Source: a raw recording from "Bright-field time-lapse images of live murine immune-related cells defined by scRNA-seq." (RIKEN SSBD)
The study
The depositors filmed single live mouse cells, then isolated each with an automated cell picker and profiled it by single-cell RNA sequencing, which gave its type. One set covers three cell lines (T cell, leukemia, hematopoietic progenitor); the other covers primary peripheral blood mononuclear cells (CD4+ T, CD8+ T and B cells).

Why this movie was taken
It is one of many recordings pairing a cell's appearance over time with its sequencing-defined type, and was not chosen for a particular event. It shows one primary blood CD4+ T cell; any other cell in view is of unknown type. Imaging is greyscale bright field, 20x objective, one focal plane, with no label: brightness is optical contrast and depends on focus. There are 30 frames, 1 min apart, 0 to 29 min. The field is 32 x 32 µm, enlarged 4x from 100 x 100 pixels (0.08 µm per pixel as shown), with fixed contrast and no frames dropped or averaged. The crop appears to be re-centred on the cell, so travel cannot be read and neighbours or debris may shift. No treatment or stimulus is recorded; medium, temperature and substrate are unknown.

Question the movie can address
What do the cell's outline, internal texture and immediate surroundings look like over 29 min, and do they change?

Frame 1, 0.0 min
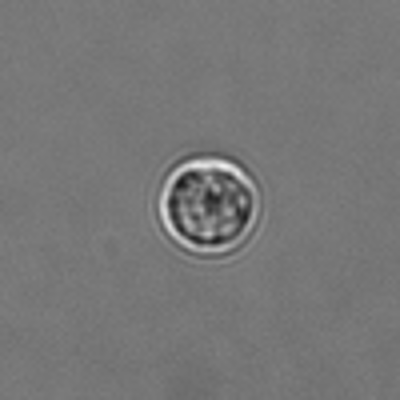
This is a single primary CD4+ T cell from mouse blood, a lymphocyte that normally circulates round and quiet until its T-cell receptor meets peptide on MHC class II. In resting T cells generally, a dense nucleus with clumped heterochromatin fills most of the volume. A thin rim of cytoplasm holds a few mitochondria and the centrosome, and an actin cortex under a microvillus-covered membrane sets the shape. Chemokine or antigen signals can break that symmetry within minutes, producing a leading edge and a trailing uropod. No stimulus is recorded here, so the film asks whether the cell holds its form or reshapes by itself over 29 min before its transcriptome is read.

At the start the cell looks unpolarised and intact: it is nearly circular and about 7 to 8 µm across, the size expected of a small, unactivated lymphocyte, with no lamellipodium, uropod or detached fragments, and no neighbour touching it. One shoulder is slightly flattened and meets a faint corner, perhaps a local cortical irregularity or the start of a shallow bulge; one frame cannot decide. The mottled interior probably combines chromatin clumps and organelles, but without a label, and with texture that depends on focus, the nuclear boundary cannot be assigned.

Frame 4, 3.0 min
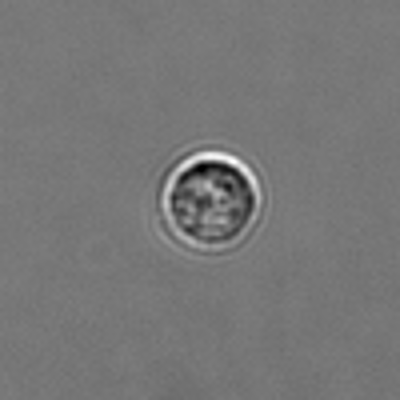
The T cell stays unpolarised, but its margin has probably been active. At 1 min a faint, smooth, organelle-free layer about 1 µm deep lay outside roughly a quarter of the perimeter, on a flank away from the flattened shoulder. At 2 min a shorter, fainter layer lay on the adjoining flank, and the rim at another side was uneven. By 3 min only a trace remained and the outline was close to a smooth circle of nearly unchanged size. The layers could be shallow blebs recaptured by the actomyosin cortex, a thin actin-driven lamella, or a fold or attached fragment turning in and out of profile. The flattened shoulder itself did not grow, which weakens the earlier idea of a bulge developing there.

The internal mottling is rearranged from minute to minute, with no patch that can be followed confidently. A loosely attached cell rolling in place would probably do this most easily, since it would present a new view of chromatin and organelles each time. Organelle movement could contribute, and small focus shifts alter the texture as well, so the rearrangement is not evidence of activation.

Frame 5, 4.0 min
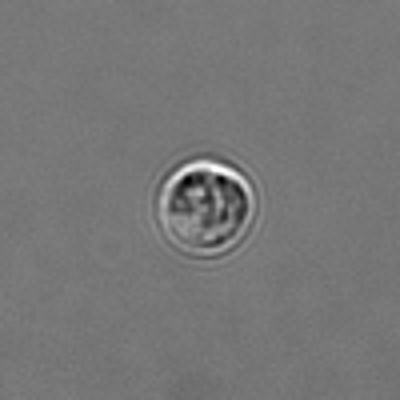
The T cell is still unpolarised, but its outline has lost some of its roundness: one shoulder is flattened and meets the neighbouring arc at a blunt corner, much like the shape at the start. Its diameter is only a few percent smaller, a change that focus alone could give, and nothing extends beyond the edge, so this is a local departure from a circle rather than a protrusion. Its return after the near-circular view at 3 min fits a fixed surface irregularity rolling back into profile. The cell also shifted nearly 2 µm against the background pattern in this minute, more than in the earlier ones, as a loosely held, rolling cell could do if that pattern lies on the dish. A fresh fluctuation in cortical tension could look the same, and one frame a minute cannot separate them.

The interior now looks lopsided, with a smooth, even sector on one side and coarse mottling across the rest. Lymphocyte nuclei generally sit off-centre, with organelles gathered in the wider cytoplasm, so the cell has possibly turned to show that asymmetry side-on. Which region is nucleus remains unknown, and a focus shift could also smooth part of the texture.

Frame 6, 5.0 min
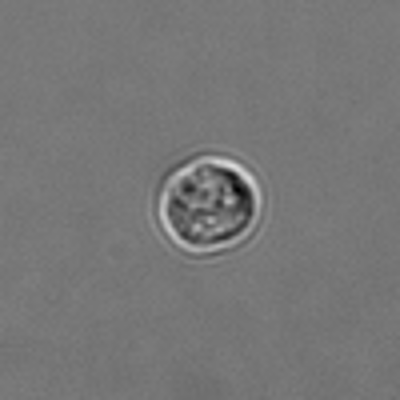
The T cell's outline is less regular now, but the cell has not polarised. The shoulder that was flattened at 4 min has rounded out, while two roughly opposite flanks are now flattened, one of them slightly dented, giving a rounded, faintly angular shape. Nothing protrudes, and the cell is at most a few percent wider, too little to separate from a focus change, so there is no sign of spreading or swelling.

Two flats at once are harder to explain by the single fixed irregularity suggested earlier. Either the surface has several shallow irregularities that rolling brings into profile, or the actomyosin cortex is deforming mildly, with tension uneven around the cell. Early shape change before polarisation is possible, but it would need to persist and acquire a front.

The smooth sector is gone and fine mottling fills the interior, so that asymmetry did not last in view. Turning of the cell probably explains this, with organelle movement or focus possibly contributing.

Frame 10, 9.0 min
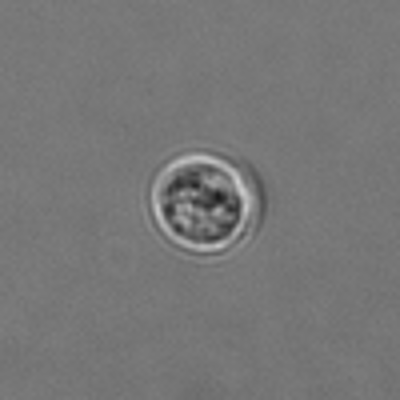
The T cell has probably pushed out a shallow, organelle-free protrusion, more distinct than the faint layers it showed at 1 to 2 min. At 9 min a smooth crescent about 1 µm deep caps roughly a quarter of the perimeter; it was absent from that flank at 8 min, so it appeared within a minute. Before this the body was slightly elongated at 6 min, then nearly round again by 8 min. A fainter, narrower layer lay at 7 min near the flanks that carried the early ones, and was gone at 8 min.

The crescent could be a bleb, where membrane lifts off the cortex and pressure fills it with cytosol, or a thin actin-driven lamella. Rolling could also have brought an existing fold into profile, although the interior keeps more of its pattern from 8 to 9 min than in most intervals, which argues against a large turn. Blebs generally swell for 10 to 30 s and retract over 1 to 2 min [PMC4632591], whereas a leading edge would persist and draw the body after it. The body remains round, so polarisation is not established, but an active cortex now looks more likely than fixed irregularities alone.

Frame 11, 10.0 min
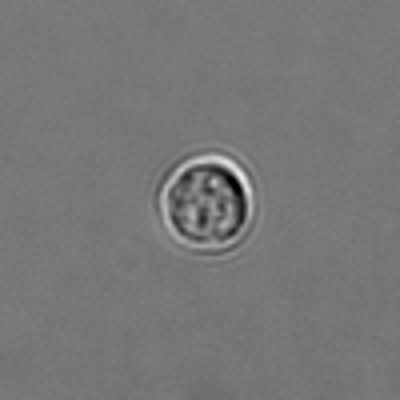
The T cell no longer shows the shallow protrusion: the smooth crescent seen at 9 min is gone, and the outline is again a single rounded edge, with one shoulder flattened to a blunt corner. A structure that appears and disappears within two minutes fits a bleb better than a leading edge. In blebs generally, actin and myosin reassemble beneath the detached membrane and pull it back. A thin fold rolling into and out of profile remains possible, and the interior texture has again rearranged completely, as rolling would produce.

Contrast is now strongest just inside the rim on roughly the flank that carried the crescent. Retracted membrane and cytosol could have thickened the cell margin there, or the fold could now overlap the body, but tilt or focus could do the same. The body is at most slightly narrower, and no front has persisted, so polarisation is not supported.

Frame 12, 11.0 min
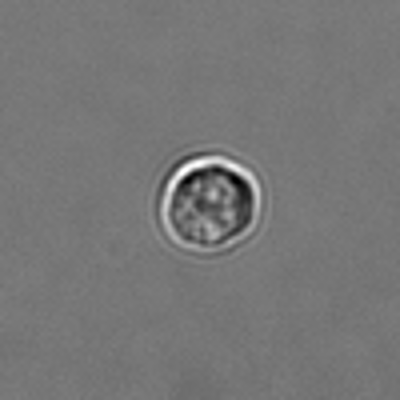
The T cell's outline has become uneven again: one flank now forms a broad, low bulge set off by a flattened or slightly dented stretch on each side. The cell is about half a micrometre wider across this flank but hardly changed at right angles to it, so this looks like local reshaping rather than swelling or a general focus change.

The bulge lies roughly where the margin had strongest contrast at 10 min and the crescent sat at 9 min. It is broader than the crescent and less distinct from the body, with a fairly smooth margin beside the mottled interior. Cytosol may be pushing out where the cortex is weaker while actomyosin tension holds the neighbouring stretches in. Recurrence near one site could mean a local bias, which makes the isolated bleb suggested earlier less certain. However, the interior has rearranged again, so rolling could have brought a fixed lobe into profile. A lasting front is still not established.

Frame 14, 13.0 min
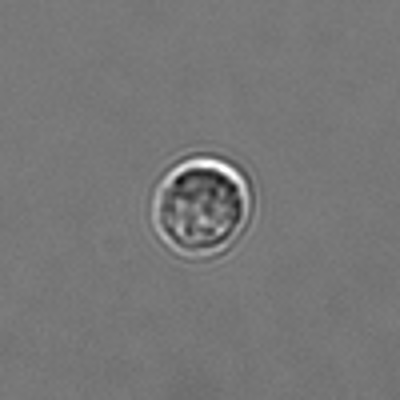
The T cell keeps reshaping its surface without settling on a front. The broad bulge seen at 11 min was gone within a minute. By 12 min the body was about 1 µm longer than wide, and a faint, thin band lay roughly 1 µm outside the opposite flank. At 13 min the body is nearly round again. That flank now carries a shallow, low-contrast shoulder, set off by a small notch where the rim steps outward.

The band could be a thin bleb or membrane fold that was then partly retracted, or filled with cytosol as the body widened toward it. With both flanks involved, the fixed local bias suggested at 11 min looks less likely. Weak spots in the actomyosin cortex may instead be opening and resealing at different places. Rolling could also have carried one lobe from side to side between 11 and 12 min, when the interior rearranged. From 12 to 13 min, however, the interior kept much of its pattern, so the body probably rounded up by changing shape rather than by turning. Because the body returned to round within a minute, its elongation is not evidence of polarisation.

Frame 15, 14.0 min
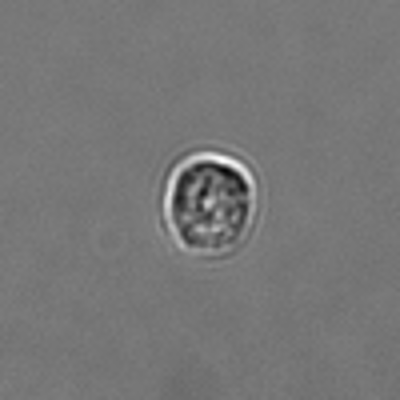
The T cell has become slightly longer than wide and blunt at one end, but it has not clearly polarised. The low-contrast shoulder and notch seen at 13 min are gone, and that flank is now a smooth, continuous arc. The body is about 0.3 µm narrower and 0.2 to 0.5 µm longer, so it has been drawn out along one axis, with the sides coming in as the ends move apart, rather than pulled in at the flanks alone. One end is flattened and meets the flank at a distinct corner, while the other end stays broadly domed.

Actomyosin tension could be squeezing the flanks, taking the shoulder back into the body and displacing cytoplasm toward the ends. The flat end could instead be a patch held against the substrate, or a flat face rolled into profile; the interior has again rearranged, which keeps rolling possible. A domed end opposite a blunt one could precede a front and rear, but the elongation at 12 min reversed within a minute, so this asymmetry would need to persist.

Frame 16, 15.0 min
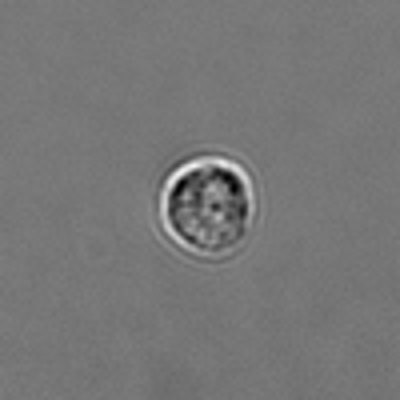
The T cell has rounded up again, so the blunt-ended shape at 14 min was not the start of a lasting front and rear. The flat end and its sharp corner have given way to a continuous curve, and the body is slightly wider and shorter, now nearly as wide as long. As at 12 to 13 min, the elongation reversed within a minute. Cortical tension restoring the round form would explain this, but so would a flat face rolling out of profile. A firm, stable substrate contact now looks less likely as the cause of the flat end.

One flank keeps a small notch, beyond which the margin has low contrast, resembling the shoulder at 13 min. This could be a shallow bleb or fold, but uneven focus along the edge could also weaken the rim. The internal mottling has again rearranged without a traceable patch, so it still cannot separate rolling from organelle movement.

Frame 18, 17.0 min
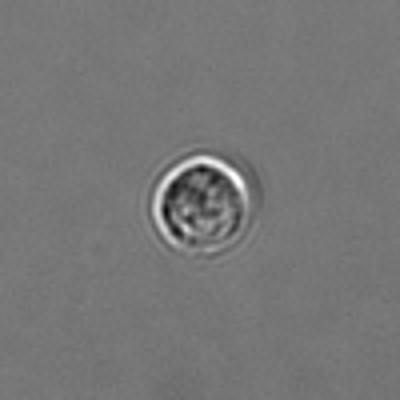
The T cell has probably pushed out another thin, organelle-free protrusion, again without establishing a front. At 16 min the body was nearly round, with only a slight angle on one flank, and the notch seen at 15 min had largely smoothed out. By 17 min a faint, smooth crescent roughly 1 µm deep lies outside a flattened flank, which meets the neighbouring arc at a blunt corner.

The crescent resembles the one at 9 min and also appeared within a minute, so the cell makes or shows this structure repeatedly. A bleb filling with cytosol, or a thin actin-driven lamella, could explain it. The body's strong rim still runs beneath the crescent, as expected if a thin layer extends past a stiffer, more rounded body. Rolling could instead have brought a lasting fold into profile, and defocus could exaggerate it; the rearranged interior does not decide. Polarisation would require the crescent to persist and the body to elongate behind it.

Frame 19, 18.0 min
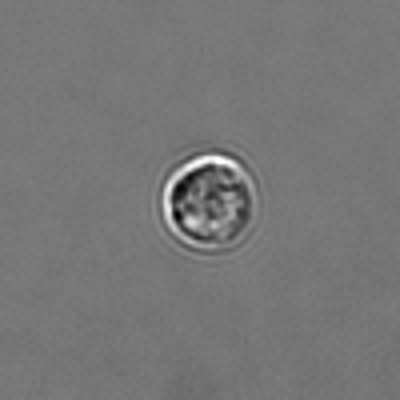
The T cell has lost its thin protrusion again without elongating behind it, so the crescent seen at 17 min was not a lasting leading edge. The flank beneath it has changed from flat to a continuous curve with a weaker rim. The body is no wider, and at most a few percent shorter, so the layer was probably drawn back rather than filled into a new lobe. As at 9 to 10 min, the crescent came and went within two minutes, which again fits a bleb recaptured by a rebuilt actomyosin cortex better than a stable lamella.

A shoulder about a quarter-turn away is now flattened and meets the side at a blunt corner. Tension may be uneven there, but the cell could also have rolled, carrying the crescent out of profile and a flat face into it. The interior has rearranged enough to allow this. Either way, the cell is still unpolarised.

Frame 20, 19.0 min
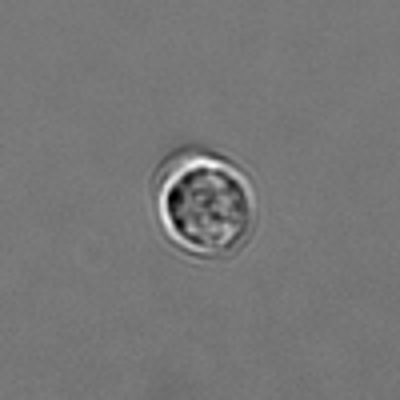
The T cell has probably pushed out a new thin, organelle-free protrusion, now on a shoulder about 100° around from the crescent seen at 17 min. At 19 min a smooth, faint layer about 1 µm deep arches over the shoulder that was already flattened at 18 min, while the body's strong rim continues beneath it. Cytosol probably lifted membrane off the cortex there, as in a bleb, although a thin actin-driven lamella remains possible.

The flat shoulder has stayed in place, and two dense patches just inside the adjoining margin look like the same pair, only slightly shifted. The interior as a whole also keeps more of its pattern than in most intervals. Large-scale rolling is therefore a weaker explanation for this crescent, though a small tilt could still expose a fold.

The far flank has also flattened more, meeting the neighbouring arc at a corner, perhaps through uneven cortical tension. This shoulder lies near the flanks that carried faint layers at 1, 2 and 7 min, while the crescents at 9 and 17 min shared another side. The cell may therefore favour two sites, but neither has become a settled front.

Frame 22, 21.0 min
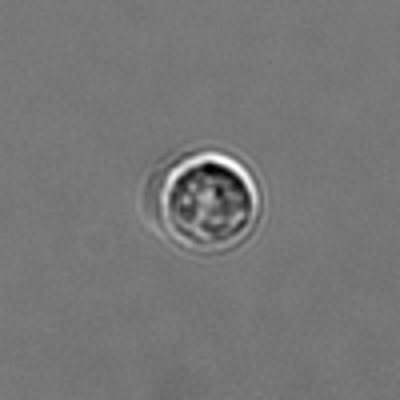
The T cell has probably withdrawn one thin protrusion and put out another in much the same region, still without establishing a lasting front. By 20 min the layer from 19 min was gone, both flattened flanks had rounded out and the body was almost circular. By 21 min a faint, smooth, organelle-free layer spans about a quarter of the perimeter, overlapping the site used at 19 min but centred 20 to 30° farther round. It reaches about 1.5 µm out, a little farther than earlier ones, while the body's rim stays round beneath it.

Its lifetime again suits a bleb, but such weak contrast suggests a thin sheet, so an actin-driven lamella or fold is now harder to dismiss; defocus could also fade a rounder bleb. Recurrence at nearly the same place could mean a locally weak cortex, or one lasting fold or attached fragment that comes and goes from view. The densest margin has shifted around the cell in the opposite direction to the protrusion, and the interior keeps some of its pattern from 20 to 21 min. A simple in-plane turn therefore does not explain the new layer, and a large roll in this last minute is unlikely, though a tilt could expose a fold. A slight peak beside the dense margin may reflect uneven cortical tension.

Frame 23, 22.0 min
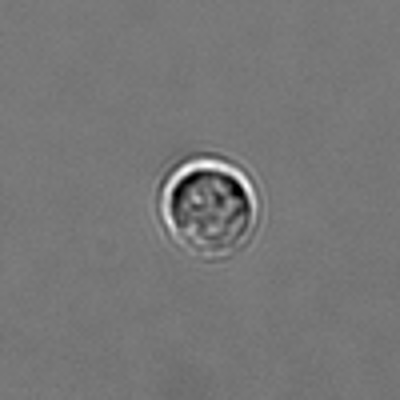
The T cell has lost the thin layer seen at 21 min and is again nearly round, so even this farthest-reaching protrusion did not become a leading edge. The flank that carried it is now a smooth arc with a strong rim, and the slight peak has flattened out. Retraction by actomyosin rebuilt beneath a bleb would explain this, though a thin lamella could also have been pulled back.

A dense internal spot and a paler one beside it appear to hold nearly the same positions within the body, so a large roll is a weaker explanation for this loss than for earlier ones; a small tilt remains possible.

Next to the cleared flank, the margin opposite the strongest rim is double-edged, although the body is at most about 0.3 µm longer in that direction. Cytosol may be pushing out another low bulge there. However, the rim on that side has been the fainter one through most of the film, which is probably optical, so tilt or defocus could produce the same edge. The cell remains unpolarised.

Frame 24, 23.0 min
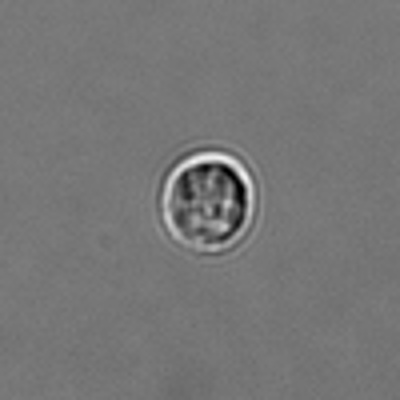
The T cell has become slightly elongated, but it still has no front. The faint, double-edged margin seen at 22 min is now a single, clearer rim, broken only by a small irregularity, and no thin layer extends beyond it. The body is about 0.3 µm narrower across its flanks, while its length through that margin has hardly changed, so it has been drawn in at the sides rather than swollen or extended.

Actomyosin tension could have drawn in the flanks and merged the suspected low bulge with the body. Tilt or a focus change could instead have sharpened the edge, so a real bulge at 22 min is not confirmed.

One shoulder is flattened and ends at a blunt corner. The densest margin now lies along the adjoining flank, and the paired internal spots can no longer be followed, so rolling again becomes plausible. Earlier elongations reversed within a minute, and this one would need to last to suggest polarisation.

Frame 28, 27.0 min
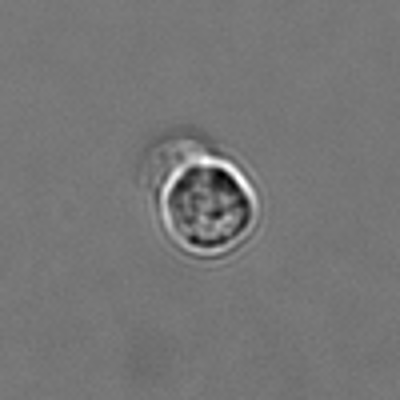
The T cell has probably extended its largest protrusion yet, at the same time as it began to leave the spot where it had been held. Until 26 min it only wavered against the background pattern, by about 1 µm a minute with no more than about 1.5 µm of net travel, as a loosely attached cell would. Between 26 and 27 min it moved about 3.6 µm. If the pattern lies on the dish, the cell was probably released from a weak attachment; drift of the instrument could look the same.

The elongation seen at 23 min had relaxed to a nearly round body by 25 min. At 26 min the cell lengthened again, with one end blunt, faintly rimmed and set off by a corner, perhaps cytosol pushing out where the cortex was weaker. By 27 min that end had rounded up, and a broad, faint lobe spanned roughly a quarter of the perimeter well away from it, reaching about 2.5 to 3 µm out. The lobe covers the flank used at 19 and 21 min and faces back toward where the cell came from.

This lobe holds two small dark spots, possibly vesicles or folds of a ruffling membrane. Its broad, faint form suits an actin-driven lamella, but its trailing position does not suit one pulling the cell forward. Membrane drawn out from a site of attachment, a large bleb, or an attached fragment would also fit. The body keeps its size and strong rim but is angular, which suggests uneven cortical tension.

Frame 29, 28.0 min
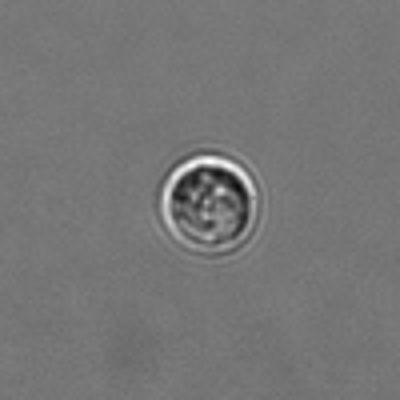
The T cell has lost its largest protrusion and rounded up within a minute, so the lobe seen at 27 min was not a lasting leading edge. No layer or dark spots remain outside the body, and the angular outline with its flattened flank has become almost a perfect circle, apart from a tiny break in the rim on one side. Cortical tension evening out around the cell would explain the rounding, and actomyosin could have drawn the lobe back at nearly 3 µm/min or faster, which suits a bleb or a collapsing lamella. The cell moved only about 1.5 µm against the background in this minute, so the lobe is missing when the movement slackens, which would fit membrane pulled out by movement and then released.

The body is no larger, but a thin lobe holds too little volume to widen it measurably. No free fragment lies nearby, which slightly weakens the debris explanation, although a piece could have left the focal plane or the crop. The rearranged mottling also allows the lobe to have rolled over or under the body. The cell remains unpolarised.

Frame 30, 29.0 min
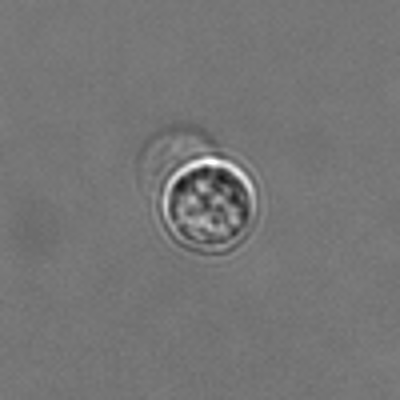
The T cell has moved about 12 µm against the background in the last minute, far more than in any earlier one, and again carries a thin sheet on its trailing side. The sheet covers about a quarter of the perimeter and reaches 3 to 3.5 µm beyond the body, slightly farther than the lobe at 27 min. It was absent at 28 min, so if newly made it emerged at about 3 µm/min or faster, a rate actin-driven lamellae can reach. It has a faint, curved outer edge and weak internal streaks, while the body keeps its size, round form and strong rim beneath it.

That flatness makes a lamella more plausible than a pressure-filled bleb, but a lamella driving this movement should lie ahead of the cell. T cells that crawl generally polarise, with a front lamella and a rear uropod, and neither shape appears here. The cell was therefore more probably carried passively after losing its hold, by flow in the medium for example, or shifted by drift of the instrument. The sheet could be membrane trailing from an attachment. It sits on the same flank as the 27 min lobe with nearly the same curvature, so both could also be one lasting fold or attached flat fragment that was hidden at 28 min.

With no later frame, persistence is unknown. The cell has not shown lasting polarity, and nothing here is evidence of activation.

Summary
A circulating CD4+ T cell is normally kept round by tension in its actomyosin cortex; a local weak point can release a bleb, and local actin assembly can push out a lamella. This cell kept a round body about 7 to 8 µm across for 29 min while its margin changed repeatedly. Faint, smooth layers about 1 to 1.5 µm deep appeared at 1, 2, 7, 9, 17, 19 and 21 min, and none clearly lasted to the next frame on the same flank. Those at 9 and 17 min shared one side, and most others clustered about a quarter-turn or more away. Low bulges and mild elongation, at 11 to 14, 23 and 26 min, reversed just as quickly. Until 26 min the cell only wavered by about 1 µm a minute against the background pattern. It then moved 3.6, 1.5 and 12 µm in successive minutes, with a faint lobe or sheet about 3 µm deep on its trailing side at 27 and 29 min. Blebs or brief lamellae may explain the small layers. The late sheets could be membrane pulled out as the cell lost a weak attachment, lamellae, or a flat fragment stuck to the cell. No lasting front or uropod formed.

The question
The movie answers this partly. The outline does change: it is nearly circular with a flattened shoulder at 0 min, blunt-cornered at 10 min, notched at 15 min and double-edged on one side at 22 min, while body size varies by only a few percent in most frames. The internal mottling rearranges in most intervals, but part of the pattern survives at 8 to 9, 12 to 13, 18 to 19 and 20 to 22 min, so the cell does not turn far every minute. Nuclear and organelle boundaries cannot be assigned. The surroundings stay largely empty except for the brief layers, largest at 29 min. The background shifts as a whole relative to the cell, so the cell's position against it can be read: held for 26 min, then about 17 µm of net movement in three minutes. Whether this is release into flow or instrument drift, and whether the layers belong to the cell, is not established. Crawling is unlikely in a round, unpolarised cell.

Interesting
1. The thin layers recur in preferred regions rather than at random. The cortex may have weak sites, or one fold or attached fragment may come and go from view. I am fairly confident that they recur, less so of the cause. Arp2/3 loss makes T cells bleb instead of forming lamellipodia [PMC7028084], so imaging every second with LifeAct and a membrane dye, with Arp2/3 or myosin II blocked, would separate the mechanisms.

2. The largest protrusions coincide with the cell's movement and face backward. They may be drawn out at a failing attachment. Confidence is low to moderate, with two events in one cell. Three other round lymphocytes from this dataset also shift in broadly the same direction, which favours passive carriage or drift. Beads fixed to the dish and free beads in the medium would test this.

3. The sheets at 27 and 29 min share a site and an edge curvature of about 3.5 µm radius. They may be one lasting structure, such as a folded lamella or a platelet or emptied red cell stuck to the surface. A migrating CD8+ T cell in the same dataset shows similarly faint ruffled sheets, but with an elongated body and uropod; a round B cell shows a faint layer on its leading side for its last three frames. Confidence is low. Confocal stacks with a T-cell membrane marker would show continuity.

